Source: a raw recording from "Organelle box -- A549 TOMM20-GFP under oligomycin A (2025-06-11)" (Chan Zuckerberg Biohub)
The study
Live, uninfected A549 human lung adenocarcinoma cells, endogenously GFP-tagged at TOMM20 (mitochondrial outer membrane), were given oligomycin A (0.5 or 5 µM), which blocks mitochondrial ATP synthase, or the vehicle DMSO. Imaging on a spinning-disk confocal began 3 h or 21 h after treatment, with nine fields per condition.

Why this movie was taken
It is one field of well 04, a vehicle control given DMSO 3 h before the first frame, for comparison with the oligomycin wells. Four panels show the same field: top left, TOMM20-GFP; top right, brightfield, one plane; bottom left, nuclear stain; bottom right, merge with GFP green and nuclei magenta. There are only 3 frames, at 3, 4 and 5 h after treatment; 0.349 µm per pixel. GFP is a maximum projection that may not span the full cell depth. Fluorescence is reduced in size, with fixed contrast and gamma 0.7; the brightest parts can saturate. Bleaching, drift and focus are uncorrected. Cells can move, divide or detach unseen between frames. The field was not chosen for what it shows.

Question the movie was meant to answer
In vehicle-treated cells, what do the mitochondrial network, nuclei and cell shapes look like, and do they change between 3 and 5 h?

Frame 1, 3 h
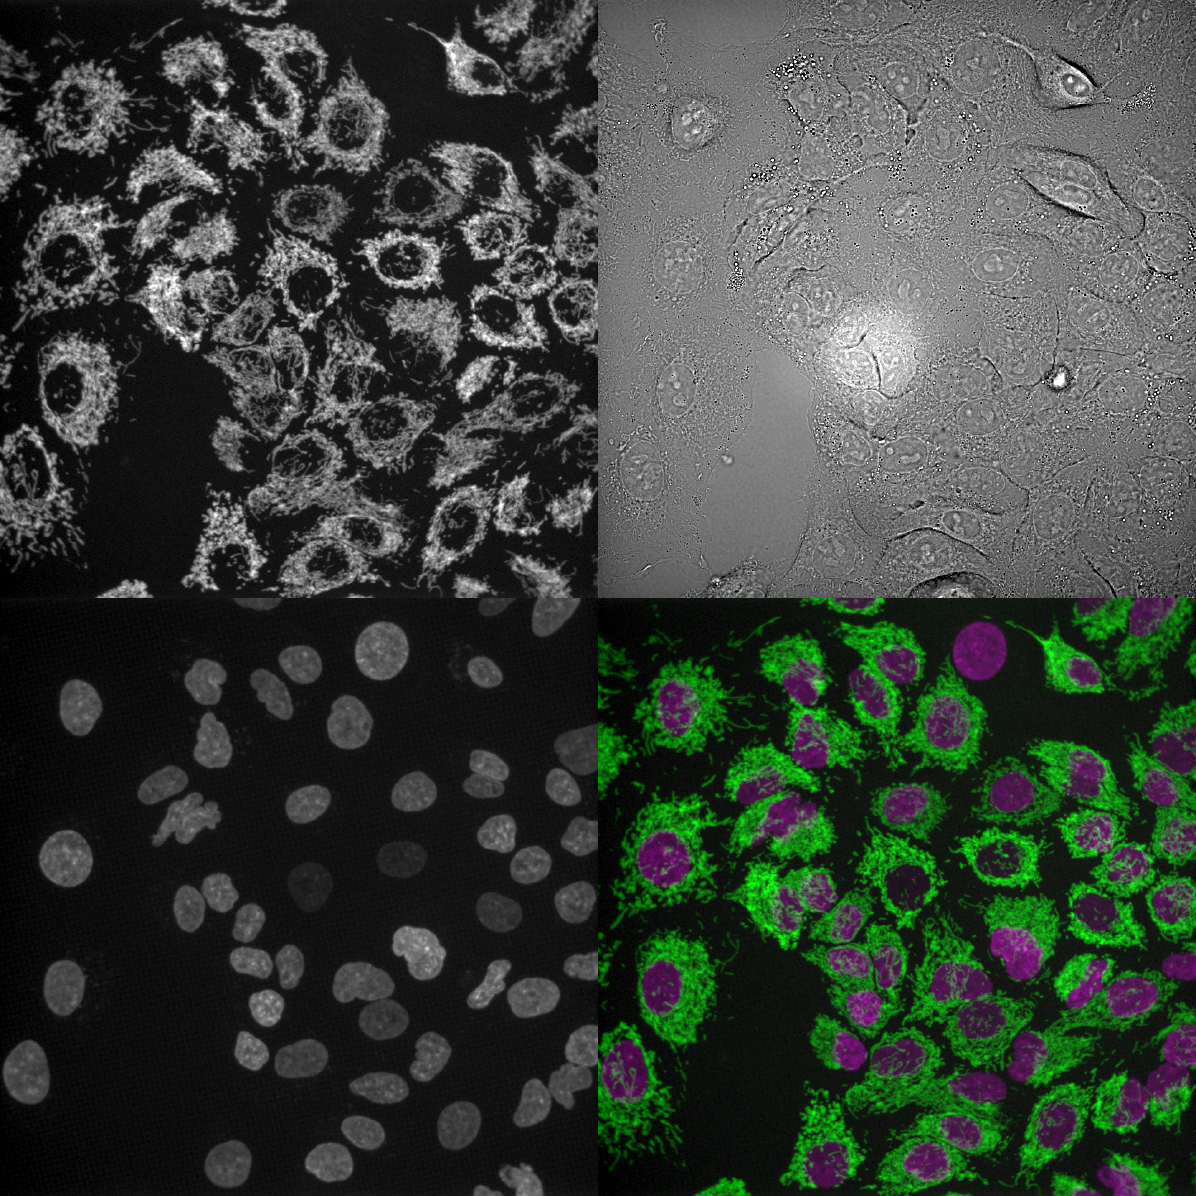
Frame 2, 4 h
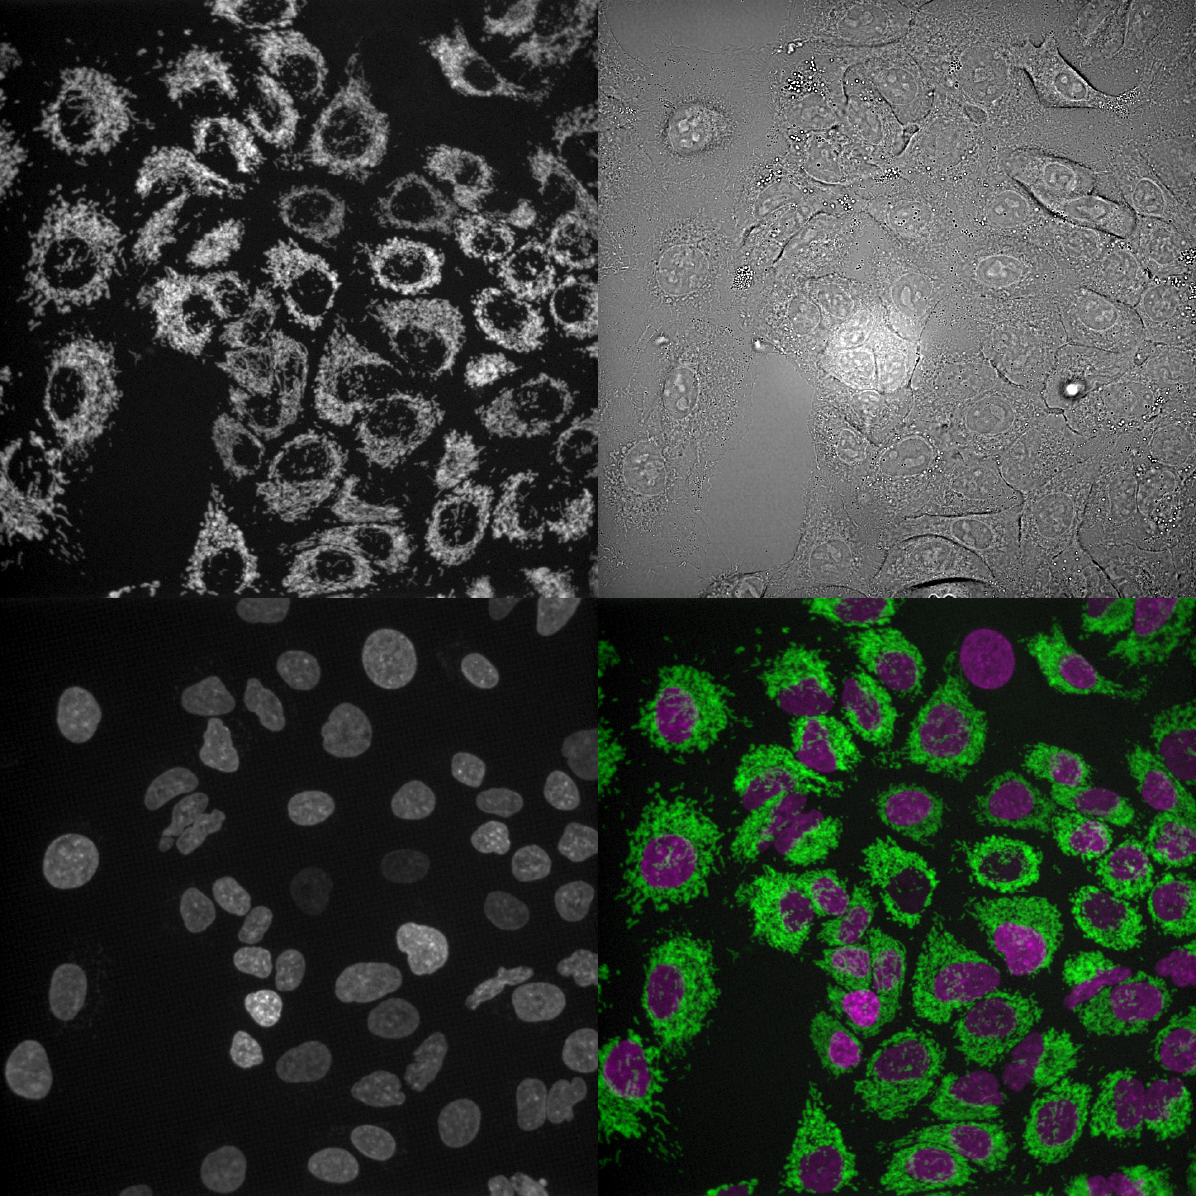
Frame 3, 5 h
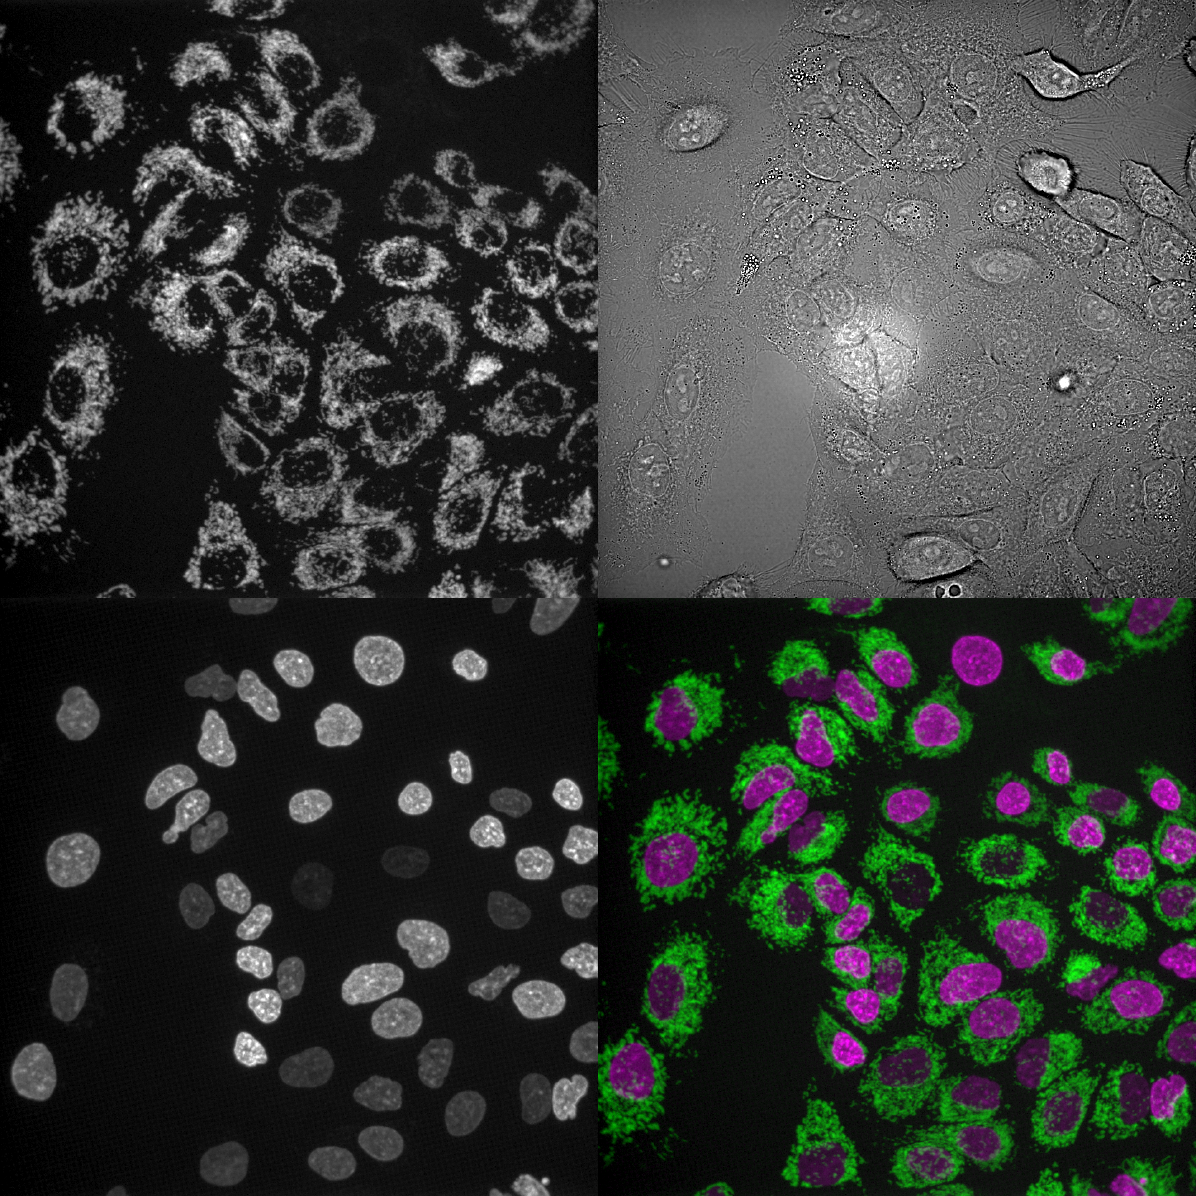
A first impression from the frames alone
Mitochondria shorten in vehicle before the nuclear-dye and main contraction responses. Frames: threads at 3 h become rods and dots by 4 h, when most nuclei still stain as before and most cells remain spread. Crowded filament-keeping cells shorten by 5 h. Inference: fission outpaces fusion as an early step of mild stress, probably from light or handling. The order suggests mitochondrial shape is the more sensitive indicator. Softer focus limits length estimates.

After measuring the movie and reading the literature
Mitochondria shorten during filming of vehicle-treated cells
In cells given only the solvent, thread-like mitochondria became shorter on average within the first hour of filming, before most nuclei took on more dye or most cells contracted, but the images cannot show the cause or whether one change leads to the next.

Two limits come first. The cause cannot be tested here: there is no unlit field, light series, dye-free well, DRP1 test or z-stack. The test of whether early shortening leads to later nuclear change in the same cell was run, but two halves of the same cell agreed poorly (reliability 0.18), so its null result says nothing either way.

What is seen is a population shift. In three vehicle fields of one well, 40 of 77 tracked cells shortened between 3 and 4 h by both length and free ends, and 17 of 77 went the other way (38). Length fell in 49 of 77 and ends rose in 56 of 77 (38, 39). In the main movie mean length went from 7.01 to 5.95 to 5.33 µm (16), and threads turning into rods can be followed by eye (2, 3, 17).

The order claimed by the first reader holds for that population. Among 66 cells whose nucleus and spread were not yet clearly changed at 4 h, 34 had shortened (38). Nuclei brightened more than 1.3-fold in 7 of 77 cells at 4 h and 43 at 5 h (23). A slight withdrawal had already begun at 4 h.

Image processing could produce part of this. Dimming hardly matters and blur lengthens the overall measure (16), but blur shortens isolated objects and lowers total length (22). The file shows only a maximum projection, so threads cut by a depth shift remain possible. Ends still rose in 23 cells that kept their GFP, though their length change was not significant (38). Ends over the nucleus partly reverted at 5 h (22).

More isolated pieces of unchanged width fit fragmentation better than swelling (22, 27). Fission was not watched, and the fall in total visible length is not what simple fission predicts.

The cause is inferred. A field with 21 h in DMSO still had threads at its first frame, arguing against the solvent (12). Its whole-field length then fell (16), but only 8 of 15 cells shortened and the per-cell test was not significant. Cells in 0.5 µM oligomycin shortened (7 of 8); cells in 5 µM began short (16, 38). Stress from the imaging session, by light or chamber conditions, is the best fit at about 65%.

The nearest paper I opened already says mitochondrial dynamics change before whole-cell signs of phototoxicity (30). What remains new is one measured instance in this archive's controls. Its use is practical: the vehicle baseline is not stable between 3 and 5 h.

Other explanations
1) Bleaching, blur or noise: simulated dimming hardly acts and blur raises overall length (16), but blur lowers isolated length and total visible length (22). As sole cause about 7%.
2) Maximum-projection truncation or z-shift cutting threads: cannot be tested without z-stacks. Against: ends rise beside and over nuclei at 4 h in DMSO-3h fields, in cells with stable spread, and in 23 cells keeping their GFP (22, 35, 38). For: GFP falls, focus varies, ends over nuclei partly revert at 5 h. As main cause about 15%; as contributor likely.
3) Fission-independent shortening (PMC5762872): predicts fatter objects; short axis unchanged, near the resolution limit (22). About 8%.
4) DMSO toxicity: the 21 h field starts thready (12), but is one field of another well. About 5%.
5) DNA-dye photosensitisation: no dependence found (dye vs ends rho -0.18, p 0.12; integrated dye -0.22, p 0.06, wrong direction) (36); low power, not excluded.
6) Contraction packing the network: slight withdrawal accompanies shortening, but 36 cells with spread >=0.95 shortened as a group (0.89, p 0.009; ends 1.11, p 0.0007) (35). Cells re-assigned between nearest-nucleus territories add noise.

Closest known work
Nearest opened: PMC11853634. Light-driven mitochondrial shape change in live imaging; its discussion says whole-cell changes mark advanced phototoxicity while mitochondrial potential and dynamics change earlier. Same: mitochondria as an early sign. Differs: fission-deficient fibroblasts, red mitochondrial dyes, pearl-necklace shape within a minute. What is left as new: only a measured instance in TOMM20-GFP A549 vehicle controls at hourly spacing, cause unknown.
PMC8161535 (opened, 32): illumination swells and rounds dyed mitochondria; differs in dose and in swelling.
PMC8114953 (opened, 31): review of phototoxicity read-outs; no such ordering.
PMC11567556 (opened, 26): low light changes mitochondrial and oxidative-stress genes in enteroids; no shape.
PMC5762872 (opened, 27): fission-independent shortening on uncoupling; a rival.
Abstract only: PMC6277708 (29), blue light and fission in R28 cells; PMC11235264 (34), cold-induced fission; PMC10329692 (37), fragmentation, shrinkage and nuclear condensation after ethanol.

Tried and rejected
Withdrawn from my first version: that shortening is 'uncoupled cell by cell' from later dye rise. The null (rho -0.04, CI -0.25 to 0.19; 22 of 40 shortened vs 21 of 37 unshortened nuclei brightened, p 1.0) rests on a measure of reliability 0.18 (38). The DMSO-21h field even gave rho 0.56 (CI 0.07-0.84, 15 cells) for ends versus later brightening, one nominal result among many tests with split-half reliability 0.08.
Whole-field orientation coherence and spectral ratio: no consistent trend (15). Total skeleton length: not specific, blur lowers it (22). Radial position as light test: rho -0.22, 0.05, -0.47 (p 0.04), -0.54 (p 0.04); the trend is more shortening away from the centre, not interpretable without an illumination map (16). Dye load: null, low power (36). Nuclear-strip overlap test: inconclusive (up to 0.86, not reciprocal), replaced by GFP strips (38, 39). Oligomycin 0.5 µM isolated objects at 5 h: noise detections, count 1,338 (22).

